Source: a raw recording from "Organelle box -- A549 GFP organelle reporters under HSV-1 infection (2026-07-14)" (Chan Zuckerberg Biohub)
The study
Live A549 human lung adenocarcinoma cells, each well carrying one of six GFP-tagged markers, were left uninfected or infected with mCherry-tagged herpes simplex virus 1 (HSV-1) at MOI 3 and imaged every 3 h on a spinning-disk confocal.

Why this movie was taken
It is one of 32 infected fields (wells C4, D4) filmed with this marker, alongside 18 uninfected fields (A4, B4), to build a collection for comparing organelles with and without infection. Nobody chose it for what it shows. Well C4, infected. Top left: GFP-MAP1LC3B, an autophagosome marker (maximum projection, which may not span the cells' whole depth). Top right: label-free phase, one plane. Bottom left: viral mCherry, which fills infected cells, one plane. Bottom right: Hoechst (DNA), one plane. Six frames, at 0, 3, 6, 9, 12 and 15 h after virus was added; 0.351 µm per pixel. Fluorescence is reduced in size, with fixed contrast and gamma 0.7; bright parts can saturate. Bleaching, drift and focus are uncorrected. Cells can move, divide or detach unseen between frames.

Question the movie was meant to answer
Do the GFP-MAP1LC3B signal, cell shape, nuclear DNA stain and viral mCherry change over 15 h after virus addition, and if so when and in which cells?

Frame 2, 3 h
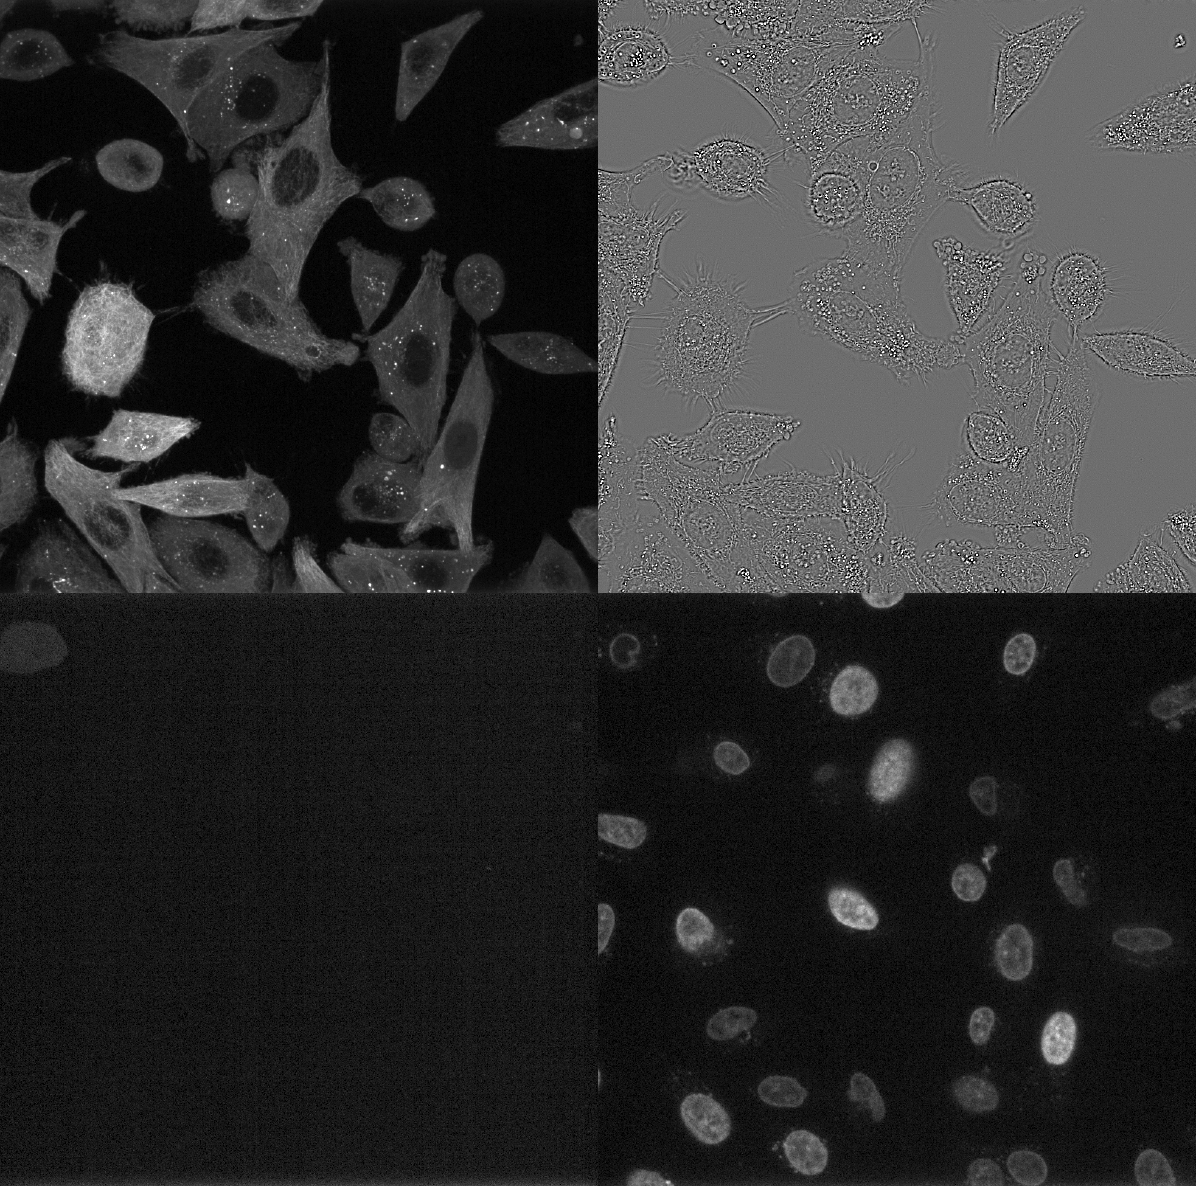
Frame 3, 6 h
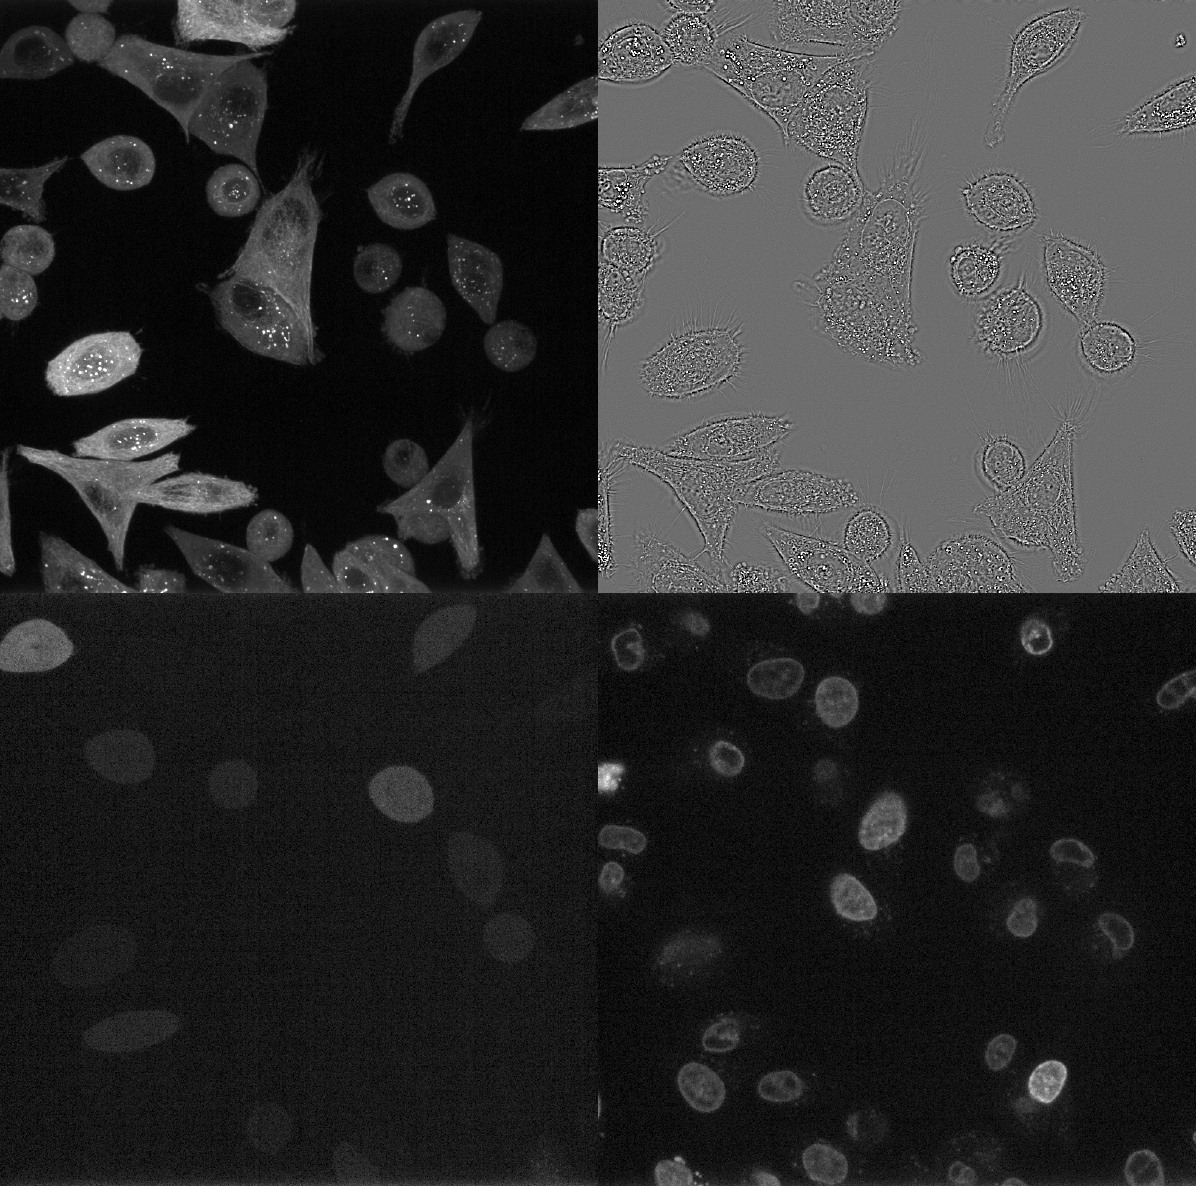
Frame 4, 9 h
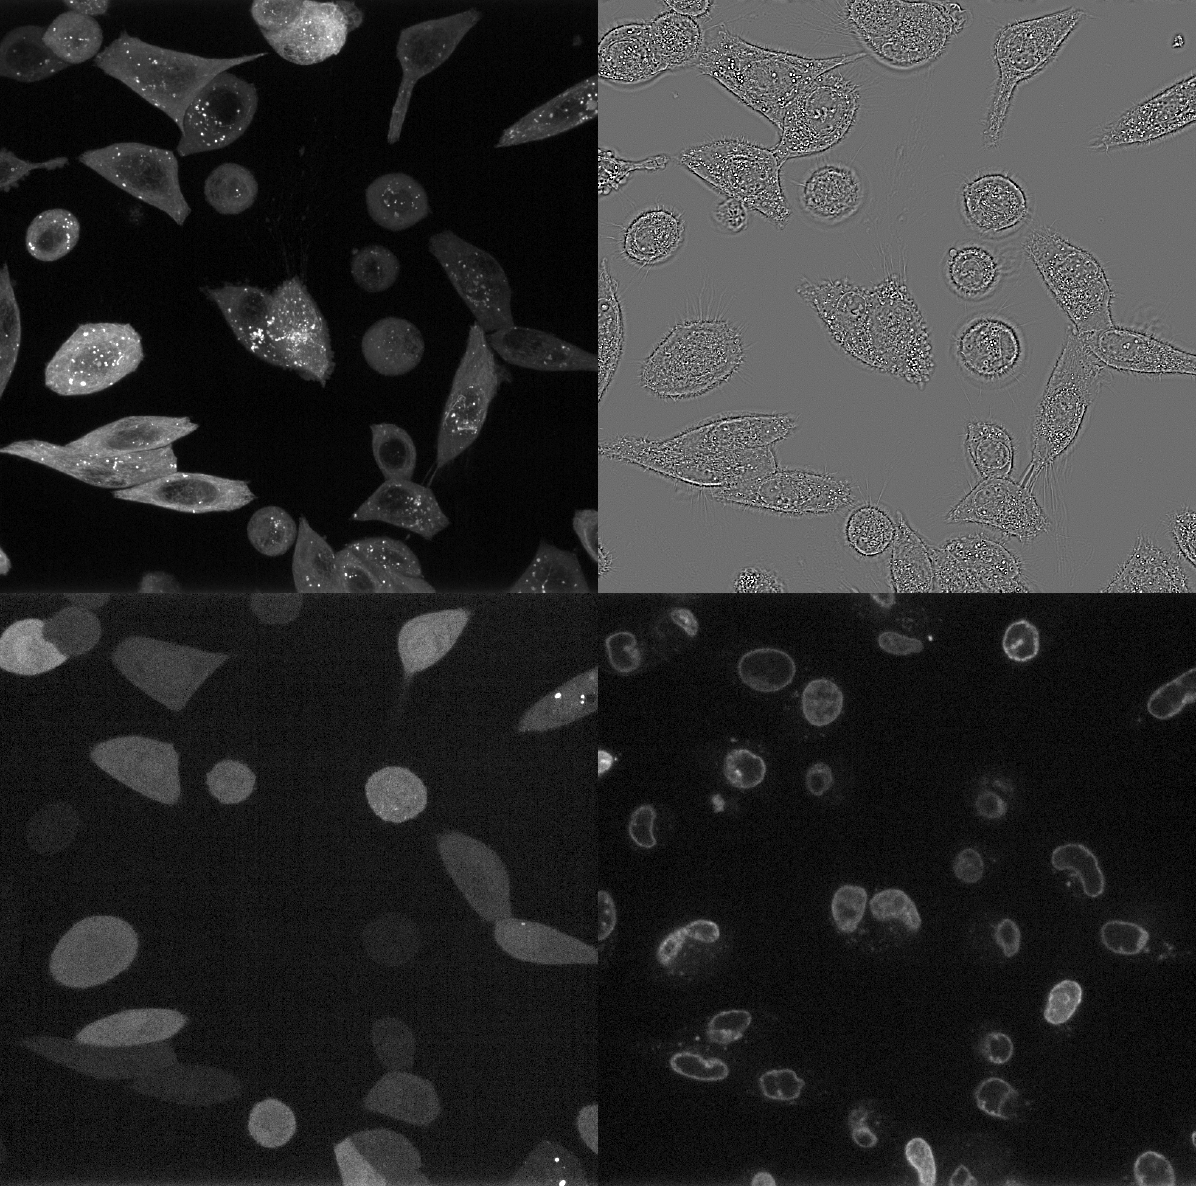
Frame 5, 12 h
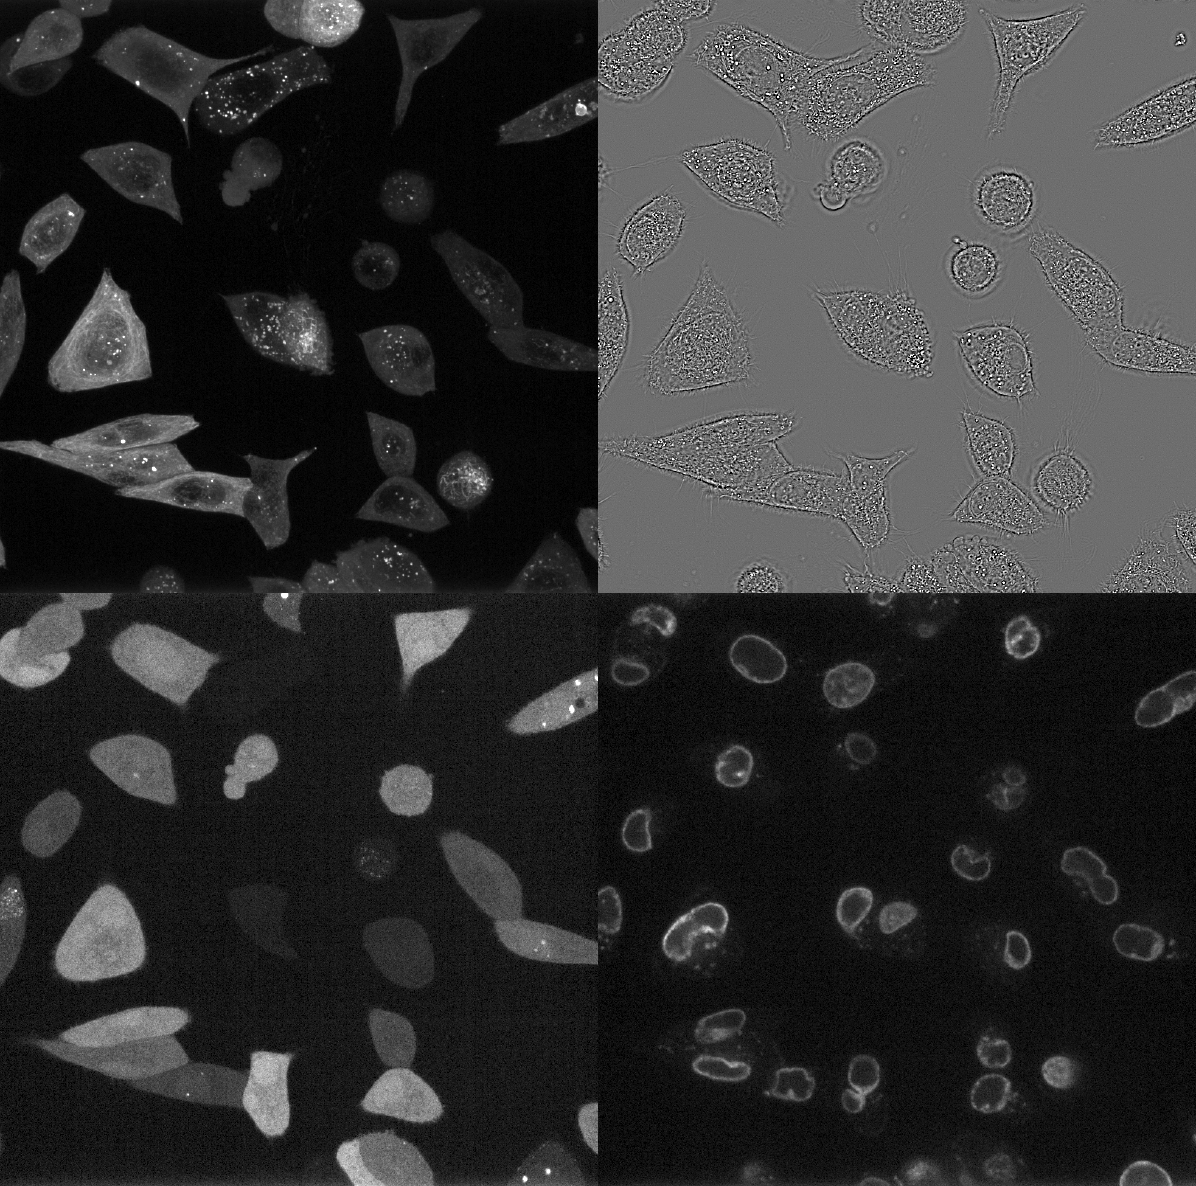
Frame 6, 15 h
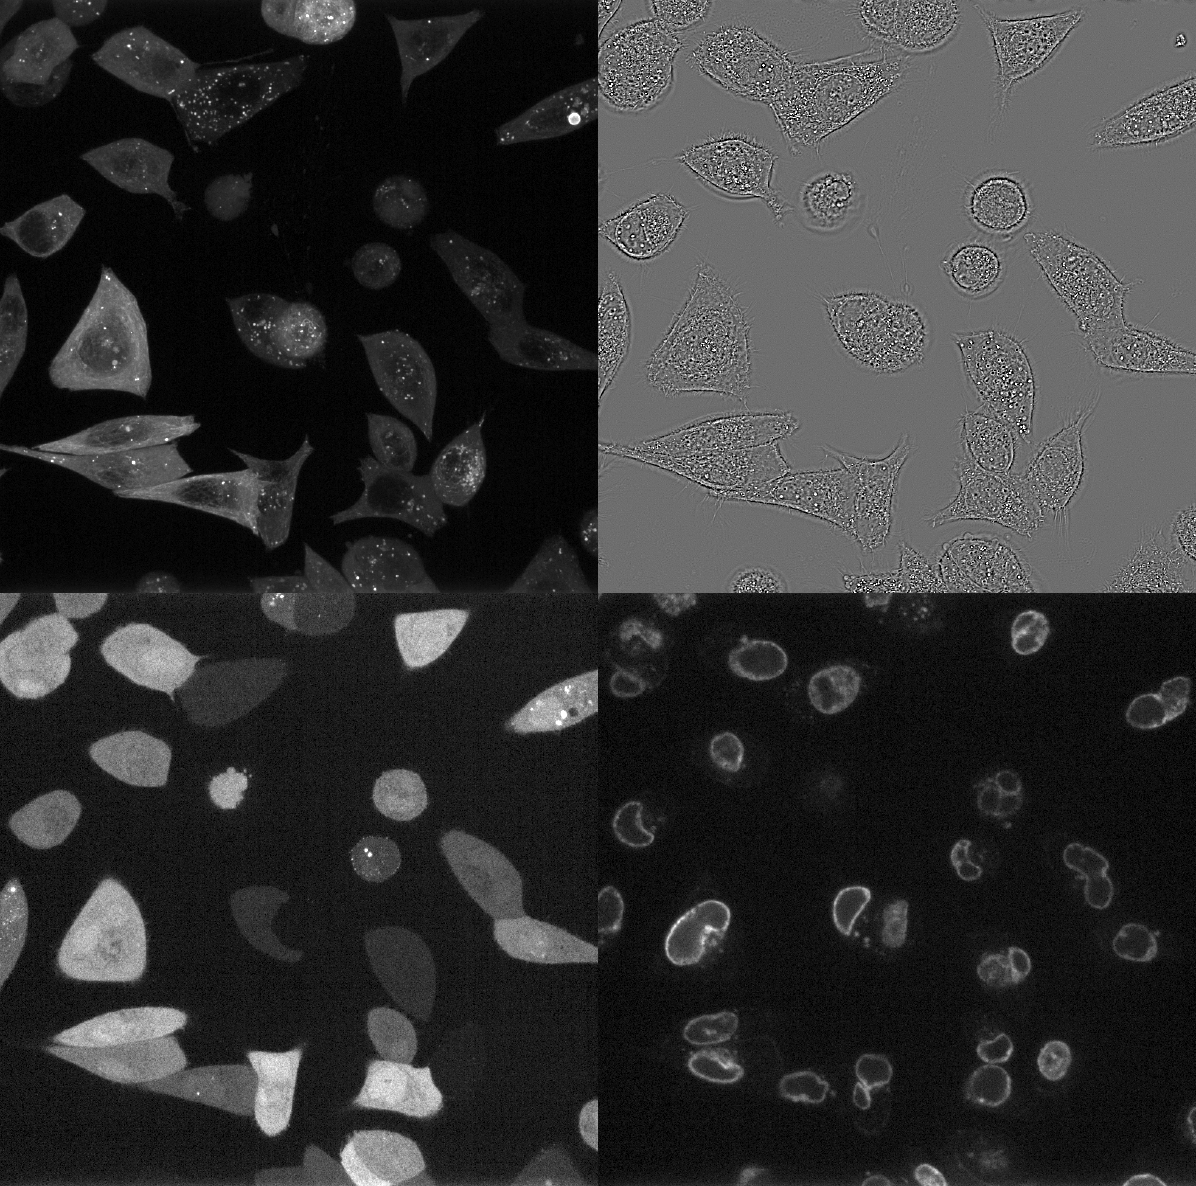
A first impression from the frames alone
A newly infected cell becomes a crescent around its still-negative, rounded, LC3B-rich partner: possible early cell-in-cell event. Seen: the two central cells are in contact from the start and contract together by 9 h. At 12 h one turns faintly mCherry-positive. By 15 h it is a crescent of mCherry curving around the partner, which has become a compact sphere and is the only clearly mCherry-negative cell left. The positive cell's rimmed nucleus is also flattened or curved on the side facing the partner. Established: in entosis and related cell-in-cell processes, a rounded inner cell indents an outer host whose cytoplasm and nucleus become crescent-shaped, and LC3 can be lipidated onto the surrounding vacuole. Inference: infection may have changed the relative contractility or adhesion of the pair, so that the infected cell begins to wrap the uninfected one. A stiff, rounded cell simply pressing on a softer neighbour would look the same in one plane, and full enclosure is not shown.

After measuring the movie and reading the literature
Rounded cell dents its infected neighbour
A cell with no detectable viral signal rounded up against an infected neighbour that came to look like a crescent; six similar pairs in other infected fields showed no swallowing by the last frame, so this looks like neighbours rounding at different times, although no three-dimensional view was available to prove it.

Enclosure could not be tested: mCherry is one plane, no membrane dye or 3D stack was available, and filming stops at 15 h. The cause of the crescent is also untested.

The crescent itself is real, in one pair. Two neighbouring A549 cells contract together; the left turns mCherry-positive at 12 h and by 15 h forms a crescent (solidity 0.81 to 0.67) around a partner that is now a sphere about 20 µm across with 2.3 times its LC3B signal. The partner's mCherry is not distinguishable from background.

Entosis as described surrounds the inner cell entirely and brings host LC3 to the vacuole. Here the contact covers 48% of the partner's edge, and six of twelve sectors outside it are at background mCherry. LC3B is in puncta with no visible ring at the boundary. The flattened nucleus is ordinary among infected nuclei, whose rimmed look matches known HSV-1 chromatin displacement (abstracts).

In the three other infected movies, six comparable pairs were found by eye and none of six was enclosed by the last frame. In three the round cell spread again; in three it stayed beside its neighbour. In four of six the round cell lagged in mCherry and all four later turned positive. In two it was the earlier or brighter cell, so an infected cell wrapping an uninfected one is not required.

The partner's state also occurs without a host. Of 15 round, mCherry-negative cells chosen by a fixed shape rule in four infected movies, 14 could be followed, and 12 of 14 turned positive. One was LC3B-rich and then respread. Two of 14 stayed negative, and 85 of 90 nucleus-like objects were positive by the end, so this shows that rounding can come before detectable mCherry, not that rounding predicts infection.

Some evidence leans the other way: the main crescent is more concave than other hosts measured (0.81 to 0.97), its fate is unseen, and the uninfected movies are a poor control because round cells there were missed by the detector. The single mCherry plane against a GFP projection could exaggerate the crescent if the sphere overlaps the positive cell in depth; averaging or splicing could not produce it.

The best account is out-of-step rounding with denting, inferred rather than shown. Early cell-in-cell invasion remains possible but unlikely. The nearest opened work on infected-cell shape is PMC6249643; only the crescent pairing in A549 is left as new. The archive's 3D phase and GFP stacks are the direct test.

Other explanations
Early entosis or other cell-in-cell invasion, about 7%. For: half-wrapping, the most concave crescent measured, nucleus flattened on the partner's side. Against: outer half bare in one plane, no LC3B ring visible at the boundary (by eye), 0 of 6 similar pairs enclosed, nuclear shape unspecific. Overlap in depth alone, about 9%: the sphere lies partly over or under the positive cell and a single mCherry plane cuts a bite; mCherry and Hoechst are single planes, GFP is a projection. Against: LC3B projection, phase and mCherry boundaries look broadly complementary. It can also coexist with denting. Truly uninfected partner rounding for another reason, about 3%: not excluded for this cell, and 2 of 14 round negative cells stayed negative. Mitotic rounding, under 1%: DNA textured, not condensed. Splice, drift or display artefact, under 1%: four channels agree.

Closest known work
Nearest opened for the shape changes: PMC6249643 (passages), label-free 3D imaging of infected HeLa; HSV-1 cytopathic effect from 8 to 10 h, and rounding early with flattening late cited for vaccinia. Same: timed shape change in single infected cells. Differs: HeLa, MOI 10, no neighbour crescents. What is left as new: only the illustration that unequal timing gives crescent pairs in A549. PMC10907354 (opened, passages): entosis review; crescent outer nucleus, inner cell surrounded by a vacuole, host GFP-LC3 recruited to it. Same: crescent. Differs: full enclosure and LC3 recruitment to the vacuole, neither seen here. PMC8534218 (opened, passages): cell-in-cell classification; inner cell entirely surrounded; cites Epstein-Barr virus transfer through cell-in-cell structures. Differs: other virus, two cell types. PMC12524069 (abstract only): stiffer inner cell pulled into softer outer. PMC5378911, PMC6832731 (abstracts only): HSV-1 pushes chromatin to the nuclear edge. Searches for HSV-1 with entosis or cell-in-cell found no direct report, in open papers only.

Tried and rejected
Nuclear crescent as evidence of engulfment: unspecific. Partner's faint mCherry at 15 h as proof of infection: too weak. Rounding as a predictor of infection: 12 of 14 turned positive, but so did 85 of 90 objects overall. Round-cell detector on uninfected movies: returned 0 but missed visible round cells, so not used. Automatic mask of the isolated cell at 15 h merged with a neighbour; replaced by a fixed disc. Two cells near the limit: D_4_11 (261,250) counted positive at 6.6 above background with a visible disc; D_4_11 (232,475) counted negative at 4.7 because its baseline was already 2.5 to 4.0. D_4_12 frame 4 host/sphere masks depend on thresholds; only images and disc values are relied on. Pairs were found by eye, so their frequency is unknown.

